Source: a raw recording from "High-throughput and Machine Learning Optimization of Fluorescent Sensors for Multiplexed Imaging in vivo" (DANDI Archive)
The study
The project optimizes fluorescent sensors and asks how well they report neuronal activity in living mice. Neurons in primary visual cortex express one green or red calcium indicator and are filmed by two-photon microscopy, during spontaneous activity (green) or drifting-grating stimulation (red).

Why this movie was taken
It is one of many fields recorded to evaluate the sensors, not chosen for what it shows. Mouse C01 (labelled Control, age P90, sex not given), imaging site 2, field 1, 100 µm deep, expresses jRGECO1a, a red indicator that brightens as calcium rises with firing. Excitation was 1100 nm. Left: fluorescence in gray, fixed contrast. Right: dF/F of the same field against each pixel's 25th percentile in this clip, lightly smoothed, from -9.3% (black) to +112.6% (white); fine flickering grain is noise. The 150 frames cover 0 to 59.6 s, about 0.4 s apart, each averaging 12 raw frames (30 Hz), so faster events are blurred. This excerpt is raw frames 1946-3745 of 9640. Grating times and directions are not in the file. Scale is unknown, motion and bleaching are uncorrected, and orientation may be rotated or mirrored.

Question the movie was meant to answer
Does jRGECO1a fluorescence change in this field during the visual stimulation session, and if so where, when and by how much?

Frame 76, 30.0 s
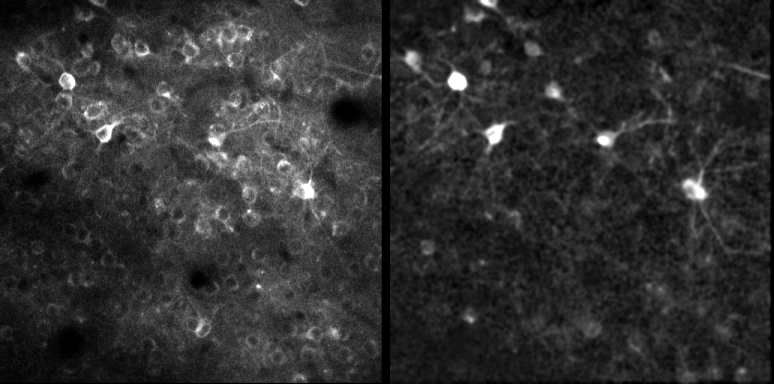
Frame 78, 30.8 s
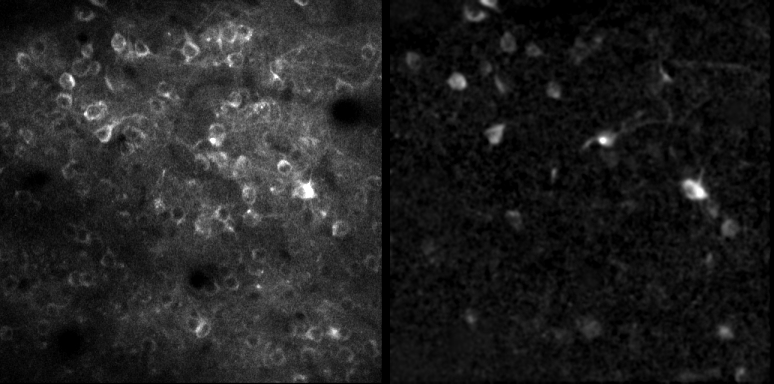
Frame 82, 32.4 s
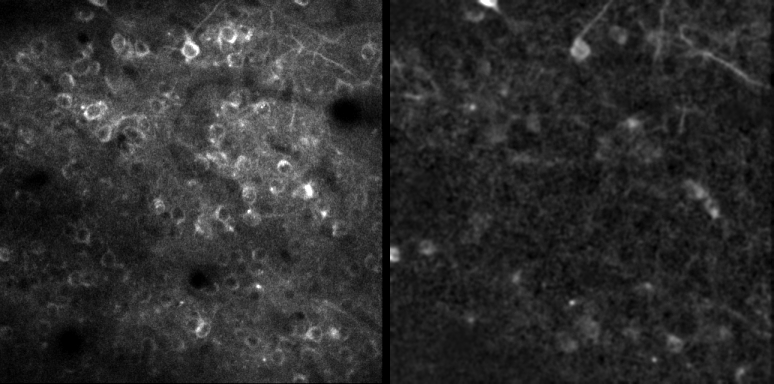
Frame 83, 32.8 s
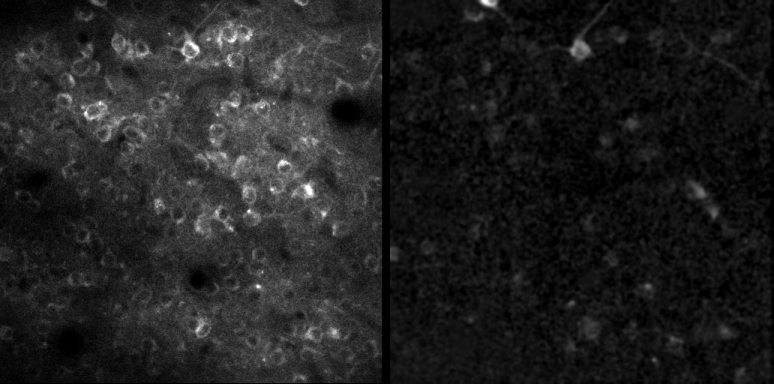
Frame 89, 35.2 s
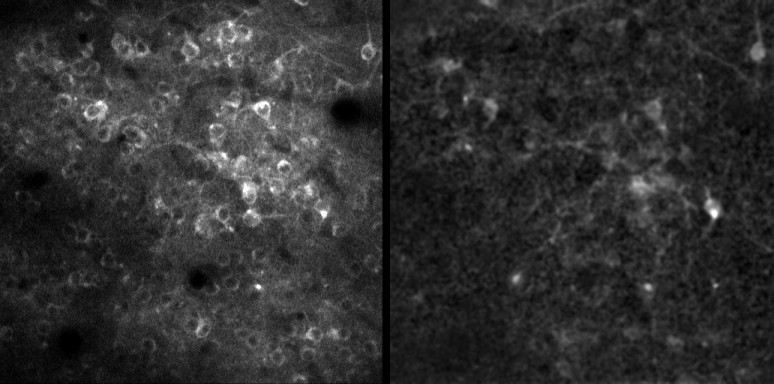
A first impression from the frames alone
A short streak and its adjacent soma are active at different times. Seen: a narrow, sharp streak is bright at 30.0, 30.4 and 30.8 s with no clear soma there, again around 38.4-39.2 s, and at 44.0 s while the soma is weak. At 37.2 s the soma and its upper process are raised but the streak is not obvious. The notes link only the later two episodes; the 30 s one appears to lie in the same place. Known: back-propagating spikes usually raise soma and proximal dendrite together, whereas NMDA or calcium spikes can stay local. Inference: either a basal dendrite with its own regenerative calcium events, or a second neuron's process passing against this soma. The two-way dissociation makes simple slower clearance in the streak unlikely.

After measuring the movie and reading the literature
Bright streak probably belongs to a second, overlapping neuron
In one spot of one recording, a bright streak at the foot of a mouse visual-cortex neuron flashes at different times from that neuron, and the branches that flash with it indicate that it is part of a second neuron lying against the first.

What could not be done comes first: there is no z-stack, no 30 Hz trace and no drug test, so the parent cell of the streak is inferred from activity, at one site in one movie. No comparable pair was found in the one other usable movie.

Two structures touch here: a pyramidal-looking soma (A) with a thick upper process, and a short bright streak across its lower-left edge. They do light at different times. At 29.6-30.8 s the streak is 45-78% above baseline and A is -6 to 11%; at 44.0 s it is 67% against 14%. At 37.6-38.0 s A peaks while the streak decays. I count 8 streak-only onset frames (3 episodes), 5 soma-only and 4 shared. The streak area always brightens somewhat when A fires.

Could the processing create this? Residual shift is at most 0.1 px. The display clips few pixels and would hide the effect. Averaging 12 raw frames cannot give opposite amplitudes lasting over a second, but it does hide the order of events at 16.4 and 36.0 s, where both rise. The one-minute excerpt limits the event count. Optical section thickness mixes the two structures and is part of the explanation.

Whose calcium is it? Pixels that rise with the streak, after removing A and neuropil, form a separate set of branches to the left, right and lower left; A has different ones. I first tested these with masks drawn from the same data, so I repeated it with the tested episode left out and two bright neighbours removed. The streak's branches exceeded A's in 8 of 8 streak-only frames and 0 of 5 soma-only frames. Masks learned on one half of the clip predicted the other half for the right partner (0.72 and 0.52 for the streak, 0.77 and 0.29 for A) and not significantly for the wrong one.

Some results are weak or contrary. Half-to-half map agreement is only 0.17-0.31. Single branches are often near noise, and two streak branches rose at one soma-only frame. Rim seeds on A partly recover the streak's branches. Correlation with a bright neighbour persists until decay is strongly removed. No second cell body is seen to light.

The simplest reading is two overlapping neurons, the second slightly out of plane. A dendritic spike in A would have to fill several divergent branches while missing A's soma.

The record is silent and no source paper was found. Contamination by touching cells or dendrites is known (PMC8815790), as is its mimicry of local dendritic events (PMC6974354). This is an ordinary example.

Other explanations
1. Basal dendrite of A with its own regenerative events: about 4%. For: streak abuts A, both rise at 16.4 and 36.0 s, and no z-stack excludes continuity. Against: several divergent branches rise with the streak in 8 of 8 streak-only frames while A's soma and own branches do not.
2. Dendrite of another in-plane neuron, mainly the bright cell C at (307,195): about 3%. For: raw r 0.68 (0.75 at one frame lag); partial r 0.55 undecayed, 0.38 at decay 0.5, and 0.19 (p 0.007) at decay 0.7. Against: -0.03 (p 0.55) for frame differences; the map is centred on the streak; the branch tests hold with C and D removed.
3. Slower clearance of a shared event: under 1%; streak-only onsets exist.
4. Motion, focus, clipping, averaging: under 1%.
Cell type of the second cell was not tested.

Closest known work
Nearest: PMC8815790 (opened, passages). A neuron's trace carries false transients from a touching dendrite or neighbour, recognised because the spatial profile does not match the cell. Same phenomenon and logic; here only the sensor, field and mapping of the contaminant's branches differ. Nothing biological is left as new.
PMC6974354 (opened, passages): V1 layer 5; warns that processes of other labelled neurons can pass for local dendritic signals. Differs in sparse labelling and reconstruction.
PMC10153397 (opened, passages): dense dendritic fields overlap heavily (40% of pixels belong to a single ROI), demixed with dendritic NMF; hippocampal CA3.
PMC8979587 (abstract only): branch-specific failure of back-propagating calcium in L2/3; bears on rival 1.

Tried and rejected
- Dendrite of C as source: raw r 0.68, lost for frame differences.
- Two-component NMF failed to separate streak and soma; four components separated them visually, traces still correlated at 0.40.
- Search for a brightening cell body below the streak: negative.
- Second candidate pair at (109,82)/(118,86): r 0.75, not independent.
- Earlier branch tests used masks drawn from the whole clip, and a check omitted f104; replaced by the held-out tests of a check.
- Detached segment's mask in a check mixed in other sources and had no onset above 4 SD; narrowed in a check.

